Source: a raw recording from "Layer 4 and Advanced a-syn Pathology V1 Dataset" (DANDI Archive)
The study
Alpha-synuclein preformed fibrils (PFFs), which seed Lewy-like aggregates, were injected into mouse primary visual cortex (V1). Neuronal calcium was then imaged in vivo, in layer 4 at 3-6 months and in other mice at an advanced stage.

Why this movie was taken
It is one of many runs collected to follow V1 activity after injection; nobody chose it for what it shows, and it may be uneventful. A live Scnn1a-Cre:GCaMP8s mouse was imaged by two-photon at 6 months; the file does not say whether it got fibrils or was a control. GCaMP8s, mainly in layer 4 excitatory neurons, brightens when they fire; it does not label aggregates. The run is labelled DG, read as drifting gratings; stimulus times are not stored. Left: fluorescence, fixed contrast. Right: dF/F in the same field against each pixel's 30th percentile, 0% black to +75% white; fine speckle is noise and embossed edges are motion. The clip is 59.6 s from a 1,500-frame run at 10 Hz, four raw frames averaged per frame (0.4 s), rigidly aligned and smoothed. Brief events are blurred. Bleaching is uncorrected; scale unknown; the view may be rotated or mirrored.

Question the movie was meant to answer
Which cells, if any, change in calcium signal during the run, when, and how are they distributed?

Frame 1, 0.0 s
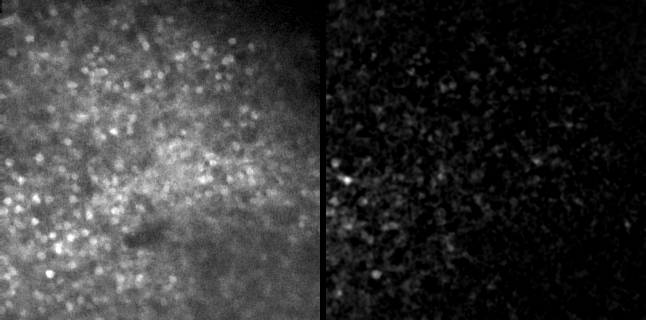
These are mainly layer 4 excitatory neurons of mouse visual cortex, the main cortical target of visual input relayed by the thalamus. When such a cell fires, calcium enters through voltage-gated channels and binds GCaMP8s, so its soma brightens quickly and then fades as calcium is cleared. Many small, round somata stand out from a hazy glow that probably comes from their intermingled dendrites and axons and from out-of-focus cells. The elongated dark gap among them is probably a blood vessel, which carries no indicator. The run probes which cells fire, presumably during drifting gratings, where orientation-tuned neurons would respond at different times. In other work, seeded alpha-synuclein disturbs synapses and neuronal activity, but this frame cannot show aggregates or reveal whether this mouse received fibrils.

The population is mostly near baseline. One neuron beside the densest group of bright somata is strongly elevated in dF/F, while an adjacent cell and another beyond that group are moderately raised, so firing appears sparse. Many somata that are bright in raw fluorescence show little dF/F, so their brightness probably reflects expression, resting calcium or focus rather than current spiking. The faint, broader elevation around this group could be neuropil activity or fluorescence not yet bleached.

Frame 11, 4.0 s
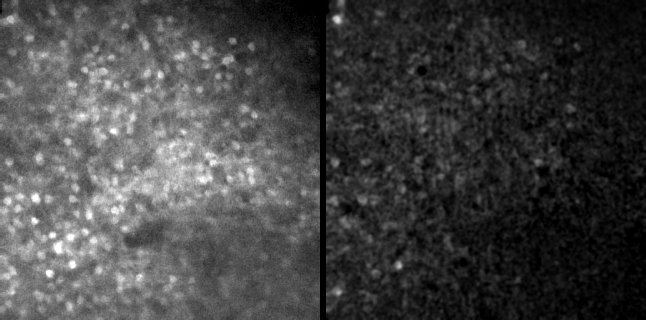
Activity passes from one small set of neurons to another, as expected if individual layer 4 cells fire in brief, sparse bursts. The strongly elevated neuron from the start dims within about a second, and the moderately raised cell beyond the dense group returns near baseline by about 2 s, consistent with firing ending and calcium being pumped out of the cytoplasm. By 3.2 s another soma beside the dense group begins to rise, and it is clearly brighter in raw fluorescence by 4.0 s. A cell in the far corner climbs over the same second and stays high, although at the image border motion could contribute.

A weak, diffuse dF/F increase spreads across much of the tissue at 2.0 s, recedes, then returns by 3.2–4.0 s. Bleaching alone cannot explain this; shared neuropil input is possible, but so is slight tissue movement. The dark, soma-sized patch lies on one labelled neuron whose signal slides gradually to about 10% below its baseline, so it may be a cell growing quieter. Without stimulus times, none of these changes can be tied to a grating.

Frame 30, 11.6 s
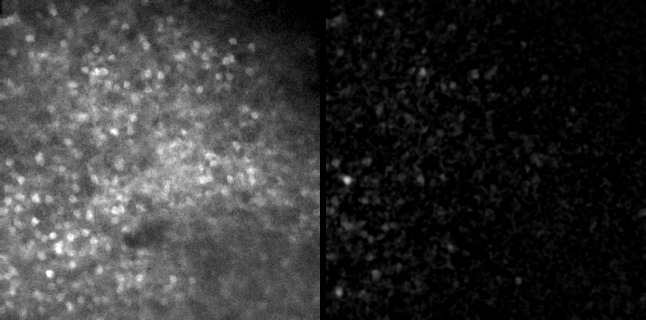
Layer 4 firing remains sparse and shifts between individual cells, though some stay active far longer than a brief burst. The far-corner cell stays high until about 8 s. The soma beside the dense group flares repeatedly, near 5.6, 6.8 and 9.6 s, before nearing baseline by 11.6 s, which suggests repeated firing followed by calcium clearance. A neuron at the upper border is raised from 6.8 to 11.6 s with separate peaks. Other events are shorter: two neighbouring cells in the middle of the tissue brighten around 9.2 s, one lasting to 10.4 s, and one of two touching upper somata peaks at 10.8 s. The strongest responder at 11.2–11.6 s, near the lateral edge, is the neuron that was firing when the clip opened; it is also raised at 8.4 s.

The diffuse elevation persists through 6.4 s, dips, returns at 9.2–10.4 s, and collapses at 11.6 s. Shared neuropil input may contribute, but embossed soma edges at 5.2–6.4 s point to tissue movement. The dark, soma-sized patch stays in one place until about 10.8 s and then returns to baseline without brightening, as expected of a neuron that is quiet for several seconds.

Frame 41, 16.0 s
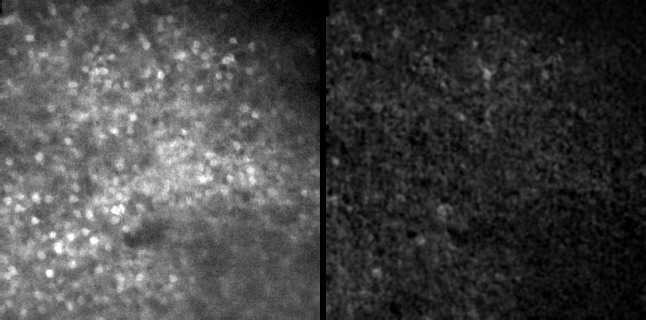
Sparse, staggered firing continues until about 15 s, then a field-wide change takes over. The edge neuron that led at 11.6 s dims by 12.4 s and rises weakly again at 13.6 s. The soma just beyond the dense group that was moderately raised at the start peaks at 12.4–13.6 s and fades by 14.4 s. Its sustained signal suggests repeated spikes, followed by calcium clearance. The upper-border neuron fires again at 13.6 s and declines slowly through 15.2 s. Two touching somata in the upper, cell-rich tissue rise together at 13.6 s and weaken through 15.2 s, so they may share input, although their signals could overlap optically.

Most of the population is quiet at 15.2 s. At 16.0 s, dF/F rises diffusely even where somata are sparse, while several soma-sized patches darken and a ring-like outline appears near the vessel. This mixture favours tissue or focal movement over synchronous somatic firing. Shared neuropil input may contribute, but stray light should add equally everywhere, whereas these field-wide changes scale with local brightness. One upper soma brighter in both views may be genuinely active.

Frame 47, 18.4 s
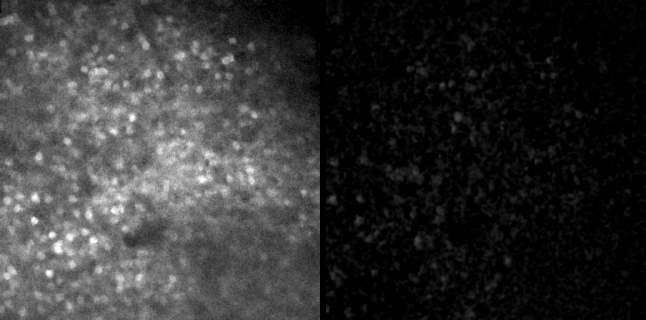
One layer 4 neuron just beyond the dense group fires a brief burst while almost all its neighbours stay quiet. Its soma, slightly raised at 16.0 s, jumps to by far the strongest dF/F at 16.4 s, then fades through 16.8–17.6 s and is near baseline by 18.4 s. This fast rise and slower fall fit calcium entering during a few closely spaced spikes, then being buffered and pumped out. It is the cell that was active at 12.4–13.6 s and moderately raised at the start, so it fires in repeated, separate episodes. The upper soma I thought possibly active is still raised at 16.4 s and then weakens, which modestly supports a real transient.

The diffuse signal falls at 16.8 s, recovers, and collapses between 18.0 and 18.4 s, even where somata are sparse. That drop is quicker than the bursting neuron's decay, favouring focal movement or changing light over shared neuropil activity. A weak patch within the dense group at 18.0 s remains ambiguous.

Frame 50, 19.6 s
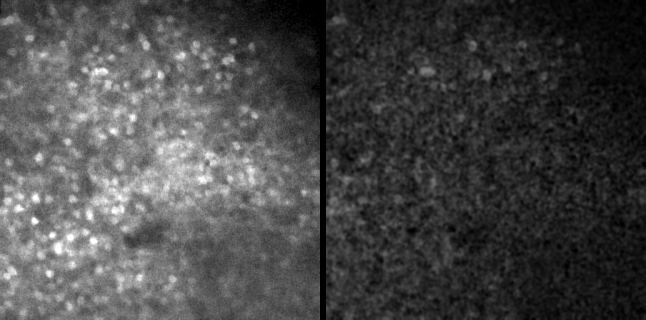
Two touching layer 4 somata in the upper, cell-rich tissue are the best candidates for real firing here. Their site is faintly raised at 18.8 s, brighter at 19.2 s, and by 19.6 s the pair stands out in both dF/F and raw fluorescence. They are probably the pair that peaked together at 13.6 s; a second joint rise fits shared input, though optical overlap remains possible. The rest of the population is quiet until 18.8 s.

The diffuse signal then returns at 19.2 s and strengthens by 19.6 s, reaching even the tissue with few somata. One-sided bright soma edges at 19.2 s and dark, soma-sized patches near the dense group again point to tissue movement, with neuropil activity possibly adding to it. Several other upper somata rise modestly at 19.6 s. They may be firing together, but a small focal shift could brighten these cells while dimming others, so the pair's rise is also not fully secure.

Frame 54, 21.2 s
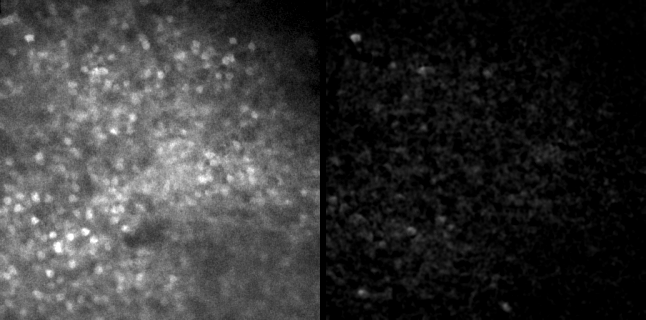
A layer 4 neuron near the upper corner, away from the dense group, fires the clearest burst of this interval. Its soma is at most faintly raised at 20.4 s, jumps to the strongest dF/F by 20.8 s and brightens in raw fluorescence, then begins to dim by 21.2 s, as expected when calcium enters quickly and is cleared more slowly.

The touching upper pair stays raised through 20.8 s while most other upper somata fade by 20.0–20.4 s. That makes real firing more likely for the pair than I allowed, and a focal shift more likely for the others. In the dense group, one soma stands out at 20.0 s and another at 20.8 s; the second weakens but persists at 21.2 s. Two cells near the lower border also remain raised from 20.4 s.

Embossed somata at 20.4–20.8 s show tissue movement, and the diffuse signal collapses by 21.2 s. The few somata that outlast it are the best evidence of sparse, scattered activity.

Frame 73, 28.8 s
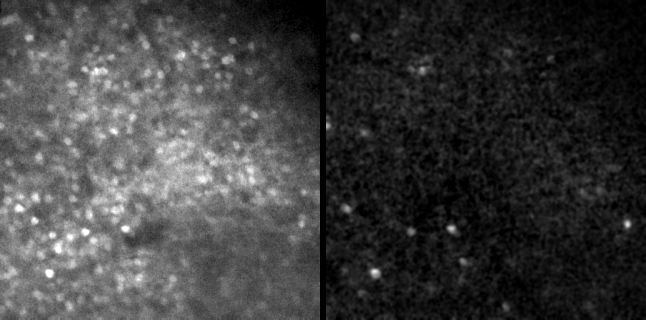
Three layer 4 neurons around the vessel and dense group fire together, in the strongest coordinated activity so far. One is the dense-group soma still weakly raised at 21.2 s; another abuts the vessel and the third lies just beyond it. All three are faintly raised by 22.4 s and very bright in dF/F by 22.8–23.6 s. The third dims by 24.8 s, flares again near 26.0 s, then fades; the dense-group cell declines by 26.4–27.6 s; the vessel-side cell stays high until 28.4 s. GCaMP8s decays far faster than this (half-decay about 0.2 s in fly visual neurons, PMC10060165), so the longer signals probably reflect continued spiking. The diffuse signal is nearly absent at 24.8–26.4 s, making tissue movement an unlikely cause.

Firing then shifts to scattered cells. Two somata toward one side peak near 27.6 s, one of them the neuron that sat below baseline as a dark patch earlier. A lower-border cell rises with them, a cell near the opposite edge is bright by 27.2–28.8 s, and the neuron just beyond the dense group leads at 28.8 s as the first three fade. This turnover could reflect different orientation preferences, but spontaneous activity would also fit.

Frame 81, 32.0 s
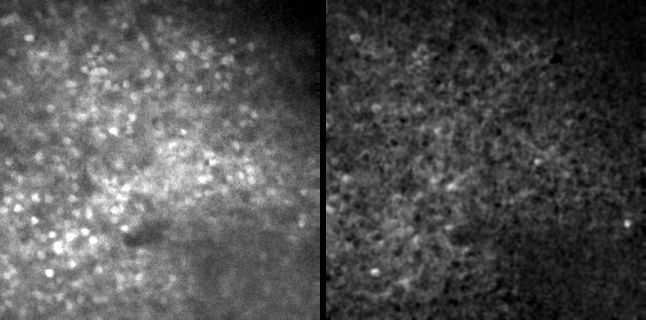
The coordinated firing winds down, leaving a few layer 4 neurons in prolonged or repeated activity. The vessel-side cell, fading at 28.8 s, stays moderately raised through 31.6 s. GCaMP8s decay alone would hardly last this long, so continued spiking is likely. The neuron just beyond the dense group dims by 29.6–30.0 s, then partly recovers by 32.0 s. The edge neuron also dims, but climbs to the strongest dF/F at 31.2–31.6 s, suggesting renewed firing. The upper-corner neuron rises too, peaking at 31.2 s and weakening by 32.0 s. Because the whole tissue darkens at 30.0 s, the early part of these dips and recoveries is less certain.

At 31.6 s, two nearby somata in the tissue above the vessel begin to rise; one is brighter at 32.0 s. By then dF/F has risen across the cell-rich tissue, but with dark soma-sized holes and ring-like outlines. One upper soma loses raw brightness exactly where a dark hole appears, favouring a focal shift, though neuropil input may contribute. The two new responders therefore remain tentative.

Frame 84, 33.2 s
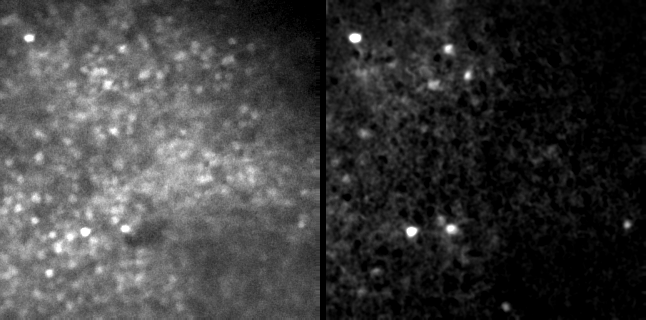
A second strongly coordinated burst begins, engaging scattered layer 4 neurons within about half a second. The dense-group and vessel-side cells, two of the three that fired together near 23.6 s, rise at 32.4 s and are very bright by 32.8 s. The upper-corner neuron goes from faintly raised to among the strongest in the same step. Two separate upper somata and a weaker elongated patch, just below the touching pair's site and distinct from it, join at 32.8 s. Shared visual input or recurrent drive would fit this recruitment; so would a spontaneous event or a change in arousal.

The diffuse signal at 32.8 s is about twice as strong on the responders' side, and some remains there at 33.2 s after it has gone from the far side. It spares inactive somata, which show as dark holes. This pattern suggests activated neuropil, the cells' dendrites and local axons, though focal shift may add to it. The responders are obvious in raw fluorescence, so movement is an unlikely cause for them. The edge neuron stays raised but dims at 33.2 s, while a lower-border cell peaks at 32.8 s. The tentative responders above the vessel vanish by 32.4 s, too soon to tell a short burst from movement.

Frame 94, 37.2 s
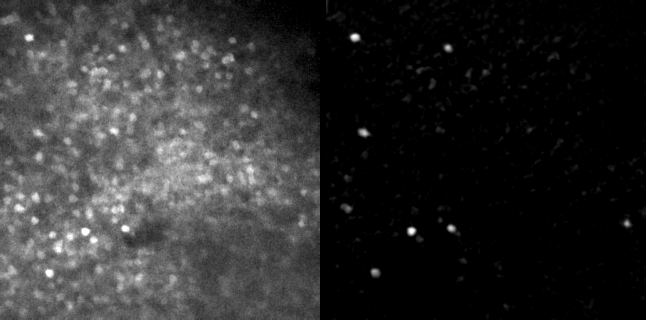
A scattered group of layer 4 neurons stays active for about four seconds after the 32.8 s burst, with about fourteen somata strongly raised at once near 34.8 s. The dense-group, vessel-side and upper-corner cells and one upper soma remain bright in dF/F through 36.4 s and are still raised at 37.2 s. The opposite-edge neuron is equally strong until about 35.6 s. GCaMP8s should clear sooner, so repeated spiking, perhaps sustained by visual or recurrent input, is likely. The soma beside the vessel-side cell, faint at 33.2 s, jumps to a very strong signal by 34.0 s and dims by 35.2 s, suggesting a shorter burst.

Recruitment is staggered: a neuron above the dense group climbs from faint at 33.2 s to strong by 34.4–36.4 s, the lower-border cell peaks at 34.0–34.4 s and fades, and the neuron just beyond the dense group peaks at 34.4 s and again at 36.8 s. The diffuse signal swells at 34.0 s, again more on the responders' side and sparing silent somata, as neuropil activation would. It is largely gone by 34.8 s, yet these somata persist, so movement cannot explain them. Part of the final dimming may reflect a field-wide drop at 37.2 s.

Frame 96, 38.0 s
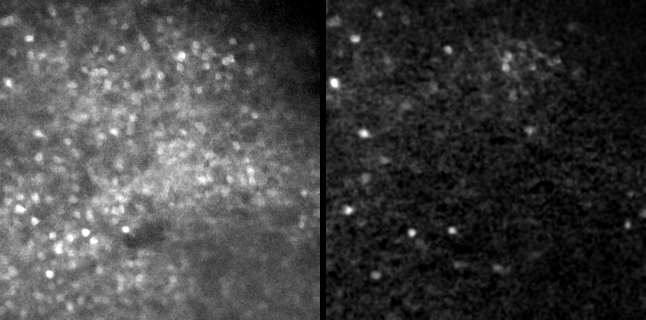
Firing passes from the long-active group to new layer 4 neurons. A cell at the edge of the imaged field below the upper-corner neuron is at baseline at 37.2 s, partly raised at 37.6 s and the strongest responder by 38.0 s, when it also stands out in raw fluorescence. A two-step rise over less than a second suggests a train of spikes that builds up calcium. A soma to one side of the dense group, weakly raised at 37.2 s, also strengthens by 38.0 s.

The dense-group, vessel-side, upper-corner and opposite-edge cells dim although the diffuse signal is now rising. Their decline is therefore probably real calcium clearance as spiking slows, more than the field-wide drop I allowed for. The neuron above the dense group stays strong, so the group does not switch off together.

At 38.0 s a cluster of upper somata brightens, one clearly in raw fluorescence. Local co-activation is possible, but the partly ring-like, mesh-like pattern and the field-wide rise also suit a focal shift.

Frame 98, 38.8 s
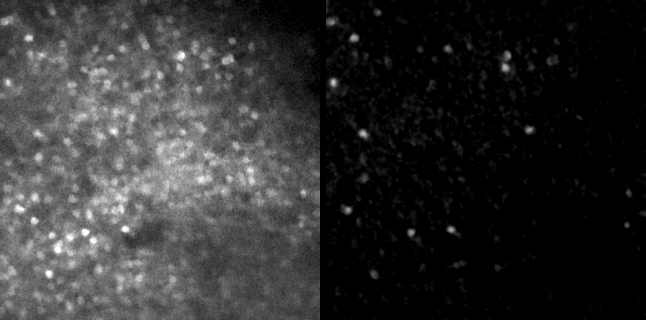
Two touching layer 4 somata in the upper tissue fire together. They are a different pair from the one that rose together at 13.6 and 19.6 s, lying several cell widths away. Both rise sharply between 38.0 and 38.4 s to become among the strongest responders, then dim by 38.8 s but stay well above their surroundings. Their joint onset fits shared input, though optical overlap is possible. I put the upper cluster's brightening down to possible local co-activation or a focal shift; this pair now looks genuinely active, while the mesh-like signal around it mostly disappears, as movement would predict.

A separate neuron between the upper cluster and the middle of the tissue, faint at 38.0 s, also strengthens by 38.4 s and persists at 38.8 s. The diffuse signal collapses at 38.8 s, so the simultaneous dimming of the border, dense-group and vessel-side cells cannot be read purely as calcium clearance. Their persistence above that drop, along with the neuron above the dense group, shows that scattered activity continues.

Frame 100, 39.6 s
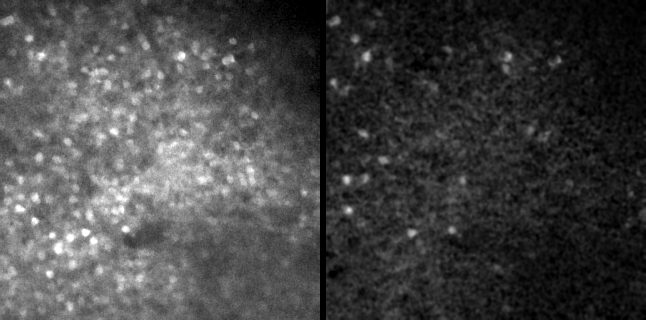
Activity is turning over again: several long-active layer 4 neurons quieten while a few neighbours start firing. A soma beside the upper-corner neuron jumps from near baseline at 39.2 s to among the strongest dF/F at 39.6 s and brightens clearly in raw fluorescence, which fits a new burst. Above the dense group, the lateral-edge neuron that was firing when the clip opened builds from faint at 39.2 s to strong at 39.6 s next to a weakly raised neighbour, and another nearby appears only at 39.6 s. The soma to one side of the dense group stays strong throughout.

The border cell that led at 38.0 s, one soma of the touching pair and the neuron between the upper cluster and the middle of the tissue all fade, as does the cell just beyond the dense group. Because the diffuse signal rises over these same steps, their dimming is better explained by calcium clearance than the ambiguous drop at 38.8 s. The dense-group and vessel-side cells weaken but persist, probably still spiking at a lower rate. The diffuse rise also covers tissue with few somata, so focal movement or changing light may contribute, and the weaker newcomers remain tentative.

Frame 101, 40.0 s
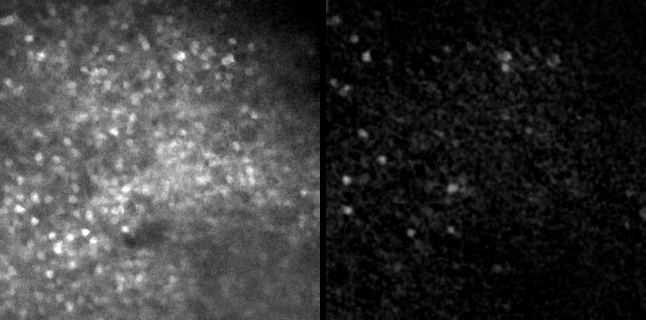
One layer 4 neuron above the vessel begins a burst while the tissue around it darkens. Its soma is near baseline at 39.6 s, then stands out in both dF/F and raw fluorescence at 40.0 s. An onset within 0.4 s fits rapid calcium entry during spiking. It occupies the site of the tentative responder that was brighter at 32.0 s, which makes that earlier transient more likely to have been real. The weakly raised soma beside it fades at the same step, so the two are probably separate cells with different firing times, although a small shift could exaggerate the contrast.

The diffuse signal collapses, even where somata are sparse, so the general dimming of active cells is not secure evidence that they stopped firing. Those that outlast the drop are more informative. The newcomer beside the upper-corner neuron and the strong somata above the dense group persist, supporting real activity, whereas one weak neighbour there nearly disappears. The dense-group and vessel-side cells remain modestly raised. In the touching upper pair, one soma now strengthens while its partner holds steady relative to the tissue around it, hinting that the two do not always fire together.

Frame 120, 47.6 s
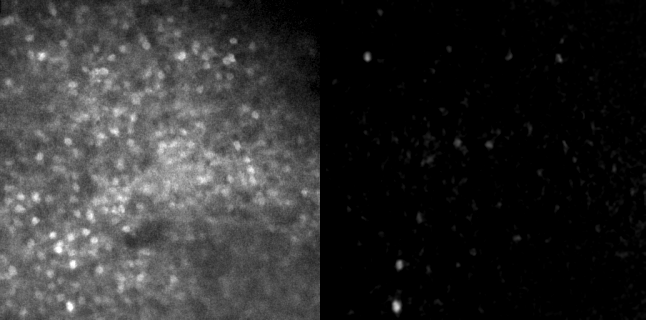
Firing narrows, regroups briefly near 43 s, then settles on a few layer 4 neurons led by one at the lower border. As the whole field darkens at 41.6–42.4 s almost every cell looks silent, so weaker activity may be hidden rather than absent. From 42.8 to 44.0 s several separated neurons rise together: one at the upper border is the strongest at 43.2 s, the soma to one side of the dense group peaks at 44.0 s, and a soma beside the site of the 40.0 s burst peaks at 43.2 s. The near-simultaneous onset fits shared input. The last two differ from the 40.0 s burst in timing, and the burst cell itself is gone by 42.4 s, supporting separate neurons.

The lower-border cell is raised at 41.2 s, stays modestly above its surroundings, then becomes the strongest responder from 45.2 to 47.6 s, obvious in raw fluorescence. So long a signal fits repeated spiking better than calcium slowly clearing from one burst. The soma beside the dense group that flared before 10 s fires again at 45.6 s and, after a dip at 46.4 s, at 46.8–47.6 s. A cell near the upper corner recovers and stays strong through 47.6 s.

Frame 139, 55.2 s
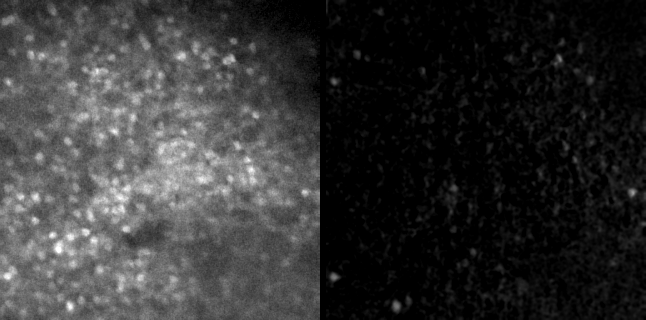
The lower-border layer 4 neuron keeps firing while its companions change around it. Its soma stays raised from 47.6 s, strengthens again near 50.4 s, then weakens to a modest dF/F signal by 55.2 s, also in raw fluorescence. Much of this decline follows a slow dimming of the surrounding tissue; relative to its surroundings the cell remains raised, so spiking probably continues at a lower rate. The neighbour just above it is already weak at 48.8 s. A cell right beside it jumps at 50.4 s and fades by 52.0 s.

A soma at the nearby lateral border, quiet at 48.8 s, is intensely bright by 50.0 s and declines gradually through 55.2 s. Dark soma-sized holes at 50.0 s suggest some movement, but the diffuse rise is about three times stronger in the tissue around these responders than elsewhere, so local neuropil activity probably contributes; the cell outlasts it, so firing is likely. A cell just below the vessel peaks at 48.4 s and again more weakly at 50.4 s.

From 54.4 s a neuron at the opposite edge brightens in both views. It lies a few cell widths from the edge neuron active before 38 s, which stays silent, so it is a newly recruited cell.

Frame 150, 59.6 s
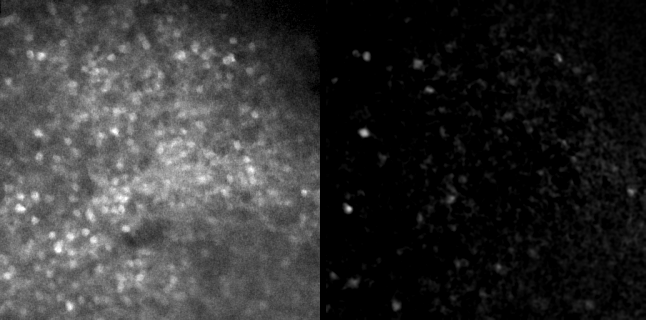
Layer 4 activity stays sparse to the end of the clip, moving mainly among a few neurons on one side of the tissue. Near the upper corner, one soma of an adjacent pair goes from near baseline at 56.8 s to the strongest dF/F at 57.6 s, brightening in raw fluorescence, then fades steadily through 59.6 s. This fits rapid calcium entry during a burst, followed by clearance; it is the neighbour that fired at 39.6 s, and its partner stays only weakly raised.

The neuron above the dense group that was active around 34–40 s rises at 56.0 s, weakens by 57.6 s, then climbs to a strong signal by 59.6 s, suggesting two firing episodes. The soma to one side of the dense group joins it from 59.2 s. These two also peaked together near 27.6 s, so they may share input. The lateral-border cell flares again at 57.2–57.6 s, together with a local diffuse rise, before fading; the lower-border cell stays modestly raised; and the opposite-edge neuron remains weakly active to the end.

The diffuse signal collapses at 58.0 s and partly returns at 59.6 s, leaving two faint upper somata tentative. Nothing here separates grating responses from spontaneous firing or reveals pathology.

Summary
Layer 4 excitatory neurons receive thalamic visual input and excite one another; spiking lets in calcium, which GCaMP8s reports. Over this minute, firing was sparse, staggered and repeatedly handed from cell to cell; about 50 sites ever rose strongly. Until about 22 s, mostly single cells or small sets fired, several of them repeatedly, with brief bursts at 16.4 and 20.8 s. Most of the population was quiet at 18.4 s. Coordination was strongest near 23.6 s, when three neurons around the dense group and vessel rose together, and from 32.8 s, when scattered cells joined two of them; about fourteen were strongly raised at once near 34.8 s. Several stayed raised until about 37 s, probably through repeated spiking. Activity then passed to a field-edge cell, a touching upper pair distinct from the pair active before 21 s, and other new neurons (38–40 s), regrouped briefly near 43 s, narrowed to lower-border and lateral-border cells (45–55 s), and ended with a few neurons mostly on one side (56–59.6 s). A diffuse signal rose and collapsed throughout. Most of it was field-wide and scaled with local brightness, so stray light is unlikely, but focal movement, changing excitation or coherent neuropil are hard to separate. At 32.8–34.0 and 50.0 s it was stronger around the responders, and in the first event spared silent somata, which suggests local neuropil activity.

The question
Partly answered. The movie shows clearly that individual neurons change, and roughly when. At 33.2 s the dense-group, vessel-side and upper-corner cells and two upper somata stand far above their surroundings; at 39.6 s several are weaker and new cells are active; at 59.6 s only a few remain strong. Responders are scattered singly or in small sets, mostly in the cell-rich tissue, with two different neurons at the opposite edge (about 26–38 s and 54–59.6 s) and others at the lower border. The sparse tissue beyond the vessel is largely silent. Weak responders and field-wide rises remain uncertain because of movement and slow dimming of the cell-rich side. Grating responses, orientation tuning and any effect of fibrils cannot be judged. A spontaneous-activity run from the same mouse at 3 months shows similarly sparse firing, with up to 12 cells raised at once, and similar field-wide flicker, so neither by itself implies a grating response.

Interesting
1. The dense-group and vessel-side neurons fired together near 23.6 and 32.8 s and were both raised at 39.6 s; their signals were strongly correlated over the whole clip (about 0.95). They may share tuning or input. I am fairly sure of the co-activity, but not its cause. Signal and noise correlations over the full run, with stimulus times, running speed and a spontaneous period, would test this.

2. Some cells stayed raised for seconds, including the lower-border neuron (above its surroundings from about 41 to 55 s, strongest at 45–51 s), longer than GCaMP8s decay should allow (half-decay about 0.2 s in fly visual neurons, PMC10060165). Repeated spiking is likely; slow calcium clearance is possible. Targeted recording with imaging would separate them, and matched control mice would show whether it relates to fibrils.

3. Many bright somata showed little dF/F. They may express more indicator, have high resting calcium, or fire steadily and so be hidden by the percentile baseline. I am sure of the pattern and unsure of the cause. Lifetime or ratiometric calcium imaging, with a structural marker, would help.

